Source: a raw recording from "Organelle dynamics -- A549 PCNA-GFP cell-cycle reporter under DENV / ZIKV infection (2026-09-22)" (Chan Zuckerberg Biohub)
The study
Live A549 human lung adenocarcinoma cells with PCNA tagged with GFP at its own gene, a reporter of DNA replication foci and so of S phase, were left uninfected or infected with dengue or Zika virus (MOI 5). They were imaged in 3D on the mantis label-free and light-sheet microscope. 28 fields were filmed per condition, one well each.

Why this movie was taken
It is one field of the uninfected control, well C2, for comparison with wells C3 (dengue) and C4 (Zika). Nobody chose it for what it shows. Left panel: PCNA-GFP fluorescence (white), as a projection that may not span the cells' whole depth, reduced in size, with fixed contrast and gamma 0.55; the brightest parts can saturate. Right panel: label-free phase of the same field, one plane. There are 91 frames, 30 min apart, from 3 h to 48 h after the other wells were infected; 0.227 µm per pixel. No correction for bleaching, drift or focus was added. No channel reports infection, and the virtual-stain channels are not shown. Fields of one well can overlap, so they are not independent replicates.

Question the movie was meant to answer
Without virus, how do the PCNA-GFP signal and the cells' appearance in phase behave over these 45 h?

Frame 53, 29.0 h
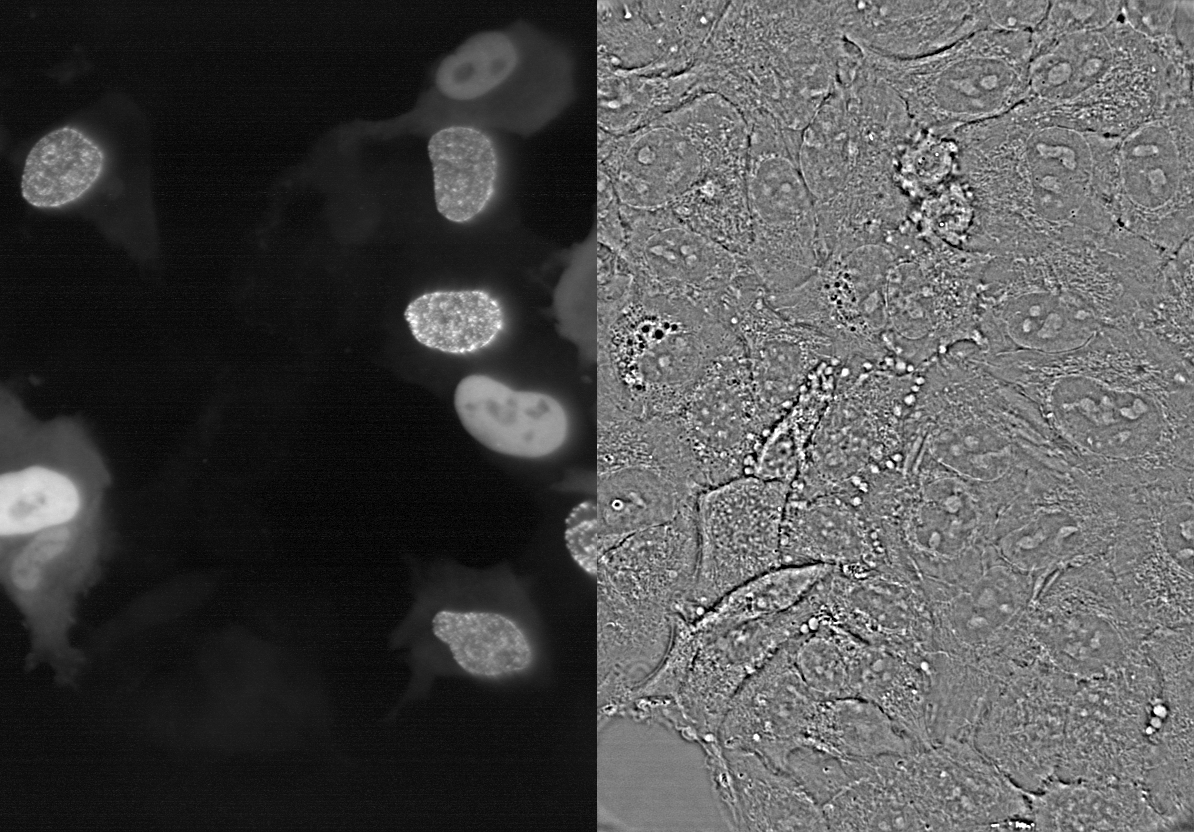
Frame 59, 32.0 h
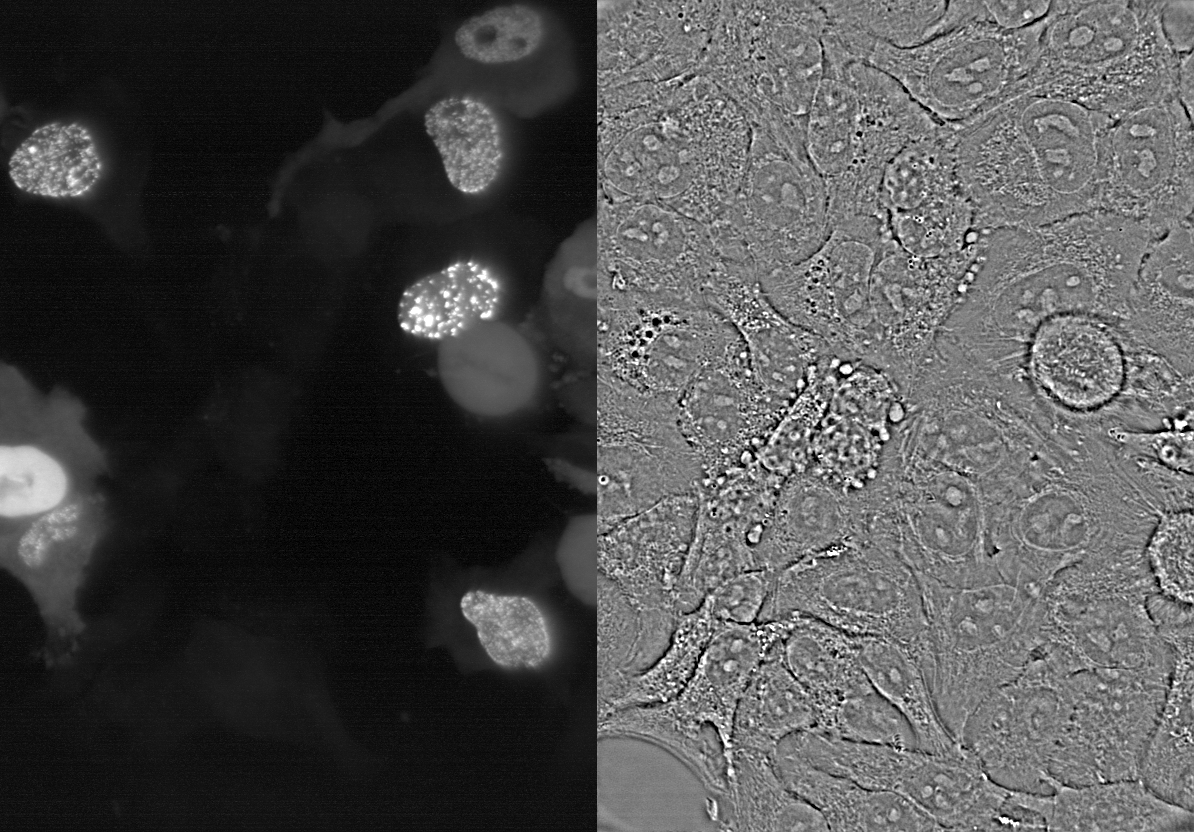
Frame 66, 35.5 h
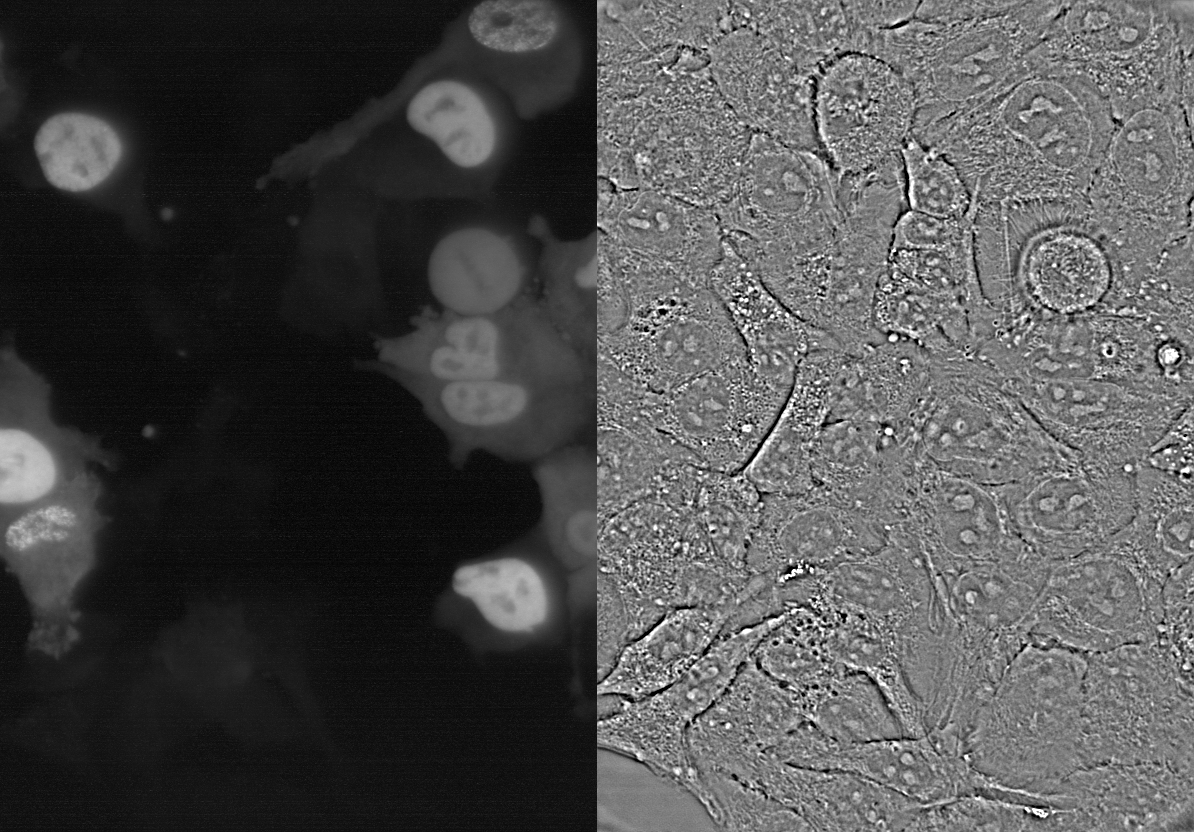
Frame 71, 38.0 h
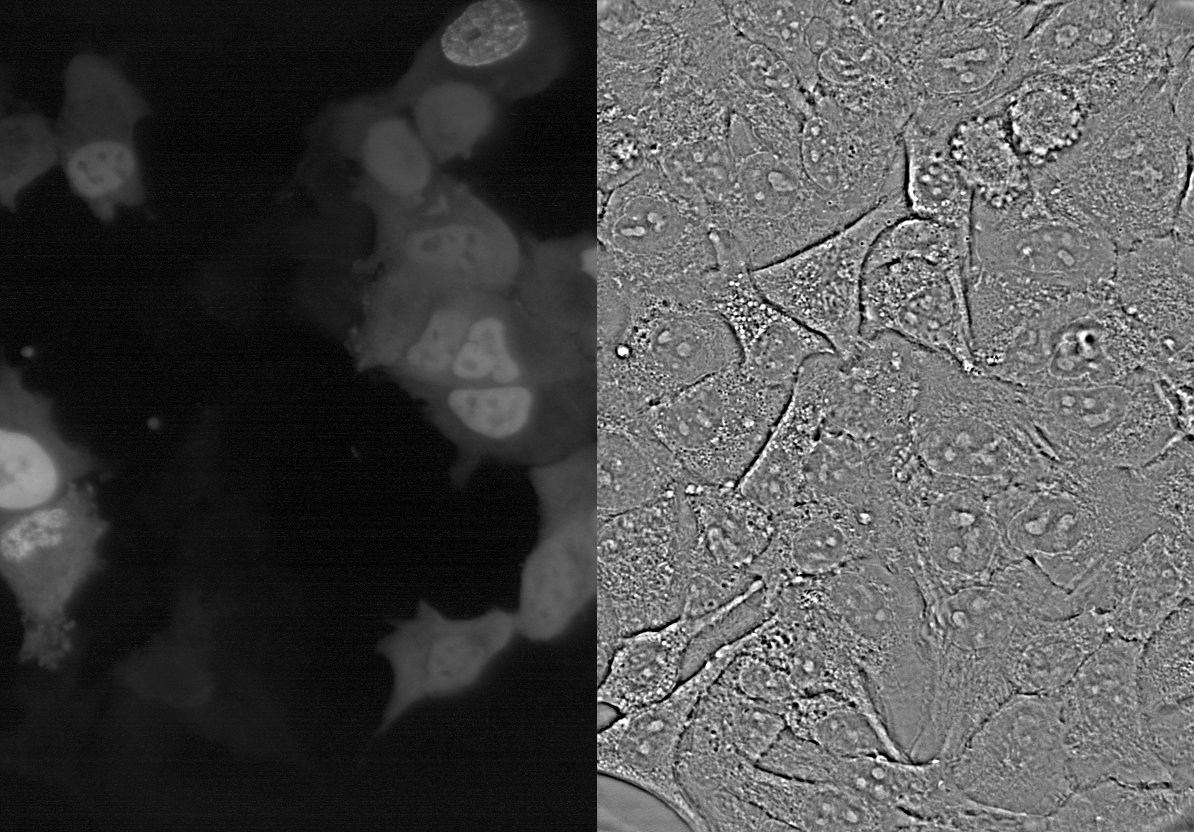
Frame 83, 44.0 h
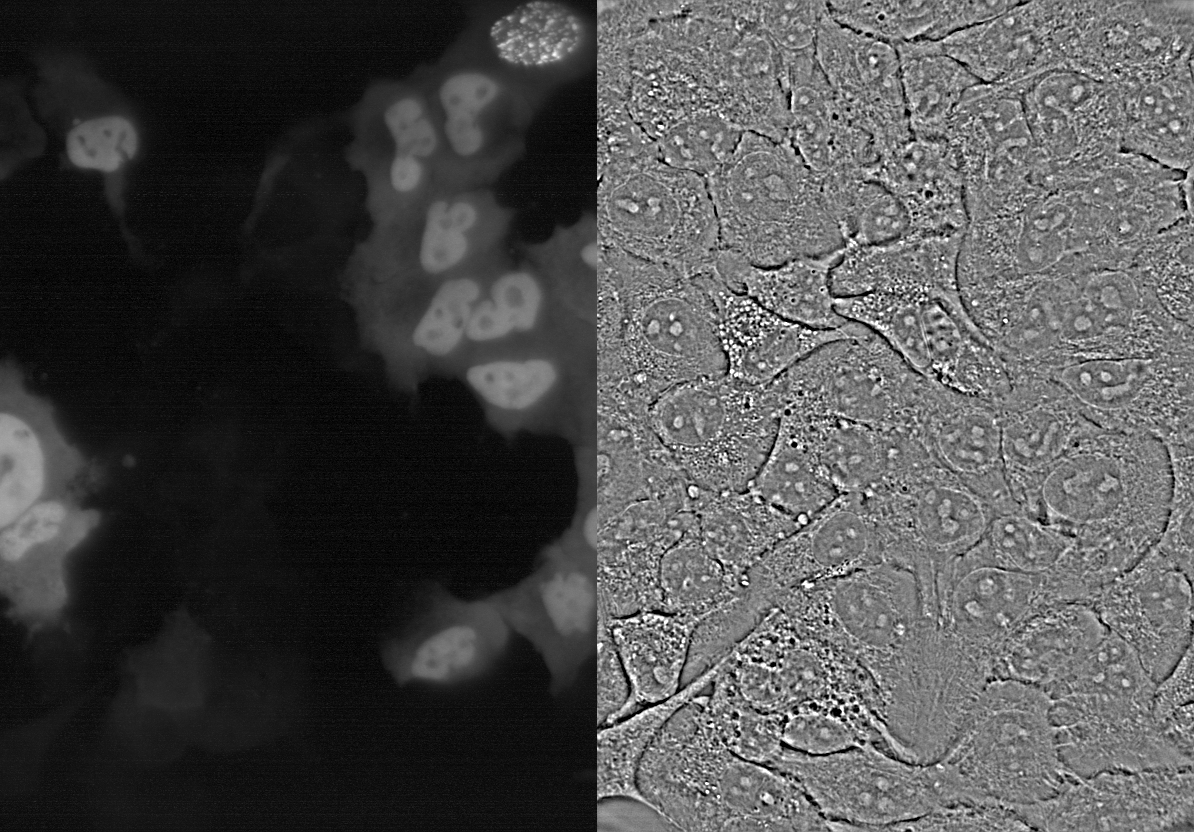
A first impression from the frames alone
A nucleus completes S phase, then neither divides nor replicates again for 20 h. Frames: this nucleus loses its foci by 28.0 h and stays large, smooth and undivided to 48.0 h. Other timed cells go from last foci to mitosis in about 1 to 4 h. The notes record its PCNA-GFP falling about 40% between 33 and 38 h, then holding. Inference: this could be arrest in G2, or mitosis skipped into a tetraploid G1. A549 cells have wild-type p53, so a p21 route is plausible. It occurs without virus, so a stalled G2-like nucleus cannot be read as infection in the sister wells.

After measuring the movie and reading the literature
Copied its DNA, then never divided
In an uninfected control dish, 1 of 50 lung-cancer cell nuclei that finished copying their DNA then spent at least 20 hours neither visibly dividing nor copying again, while its replication protein PCNA slowly declined; the other 49 divided within 1 to 6 hours.

A cell that has finished copying its DNA normally divides within hours. In five fields of this uninfected well, 49 of 50 followed nuclei did so: from loss of the last PCNA foci to mitotic rounding took 1 to 6 h, median 2 h (found automatically, timed by eye). One nucleus at the left border did not. It was in S phase from its entry at 15.5 h, showed coarse late-S foci until 27 h, lost them by 28-28.5 h, and stayed a single smooth nucleus to 48 h. Every frame was viewed: no rounding, no envelope breakdown, no swap, no new foci. The first reader's observation stands, though part of the nucleus is always out of view.

What it means is less certain. DNA content, cyclin B1, p21 and damage, the tests that would decide it, cannot be run here.

The brightness claim needs correction. All five fields dim together at 36-38 h and recover, so part of the reported 40% step is instrumental. A real fall of 44% remains, spread over many hours, and the nucleus-to-cytoplasm ratio slides from 6.9 to 2.8. Reference medians are 14.6 in G2 and 3.3 in G1. Against a firm reading, those ranges overlap, the rings were not matched, the target began low for G2, and about a third of the ratio's fall comes from a brighter cytoplasm.

Could the image processing have made this? A projection could distort the ratio if the cell's thickness or depth changed, and gamma and saturation limit absolute values, though almost no target pixels were saturated after 28 h. None of these would hide the dispersal of PCNA at mitosis, and no frames were skipped; 30-min sampling is shorter than most mitoses seen.

The best reading is exit from the cycle out of G2 (about 50%); lasting G2 arrest is the main rival (about 30%). The nearest opened paper shows that loss of tagged endogenous PCNA marks cycle exit (PMC5464964), with HeLa an exception; G2-to-G1 bypass is published after induced damage or cyclin E. What is left as new is an untreated A549 example and a baseline count.

For the virus comparison, the reader's warning holds for a single cell: a stalled nucleus can occur without virus. Frequency could still be informative. In the one dengue field opened, two nuclei divided and two neighbours did not; one of these died and the other kept a ratio of 9 to 18 for over 16 h. That is too few to compare. No paper comes with the record. Next: count such cells over all 28 fields per condition with the archive's lineage graph, then stain for DNA content, cyclin B1 and p21.

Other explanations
1. Sustained G2 arrest with slow PCNA loss, still able to resume, about 30%. For: one smooth undivided nucleus; ratio ranges overlap. Against: an undivided nucleus in the dengue field kept its ratio at 9-18 for over 16 h, so lasting non-division need not lower it; but that is another condition, and one nucleus.
2. An already abnormal (polyploid or senescent-prone) cell that fails to divide, about 12%; overlaps with the above. For: brightest of the nuclei pooled at S end, and its neighbour's daughter was lobed. Size cannot be measured at the border.
3. Missed division or nucleus swap at the border, about 2%. Mitoses here show as round, dim, diffuse cells for 1-3 frames; none seen in any frame.
4. Dimming, bleaching, focus or a change in cell thickness as the whole cause of the PCNA fall, about 5%; they cannot explain the missing division. Shared dimming is real but reversible. Thickness or depth could contribute to the ratio.
5. Light damage as a trigger: untested; the 49 dividing nuclei had the same light.

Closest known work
NEAREST OPENED: PMC5464964 (passages): endogenous mRuby-PCNA; nuclear PCNA loss is an early marker of cell-cycle exit after serum starvation or contact inhibition, not seen in confluent HeLa. Same type of reporter and readout; exit there was induced.
PMC12316910 (passages): induced G2 DNA damage causes p21-dependent collapse of G2 into a tetraploid G1 without envelope breakdown. Same outcome as inferred here.
PMC7619399 (passages): cyclin E-driven mitotic bypass in U2OS; most of those cells then re-replicated, unlike this one.
PMC5364389 (passages): natural S-phase damage raises p21 in the mother's G2; G2 arrest in the passages read followed Nutlin-3 or aphidicolin, in RPE1.
PMC5418196 and PMC10659931 (abstracts only): G2 exit to senescence; enlarged cells withdraw.
LEFT AS NEW: one untreated A549 example and a baseline count of 1 of 50. I did not find this in the passages read; the papers were not read whole.

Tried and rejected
Sought the cropped half in other fields: template matching of phase found no overlap with the four C2 movies (peak correlation at most 0.061). The tracker's track for this nucleus is a chimera starting on the lower neighbour, so I relied on direct viewing. A first intensity measurement merged target and neighbour and one script failed; the re-measure is clean for frames 51-74 and 86-91, less reliable between. Rejected dimming as the whole cause of the fall. A search for long smooth stretches found nine; all begin at the start of a track, so what preceded them is not recorded and I did not trace each back. One (field 0134, bottom border) was smooth from frame 1 to 32, later had foci, and left the field after S phase, so it is not scored. NOT RUN: a ring-matched G1/G2 reference, a Zika movie, more dengue fields.

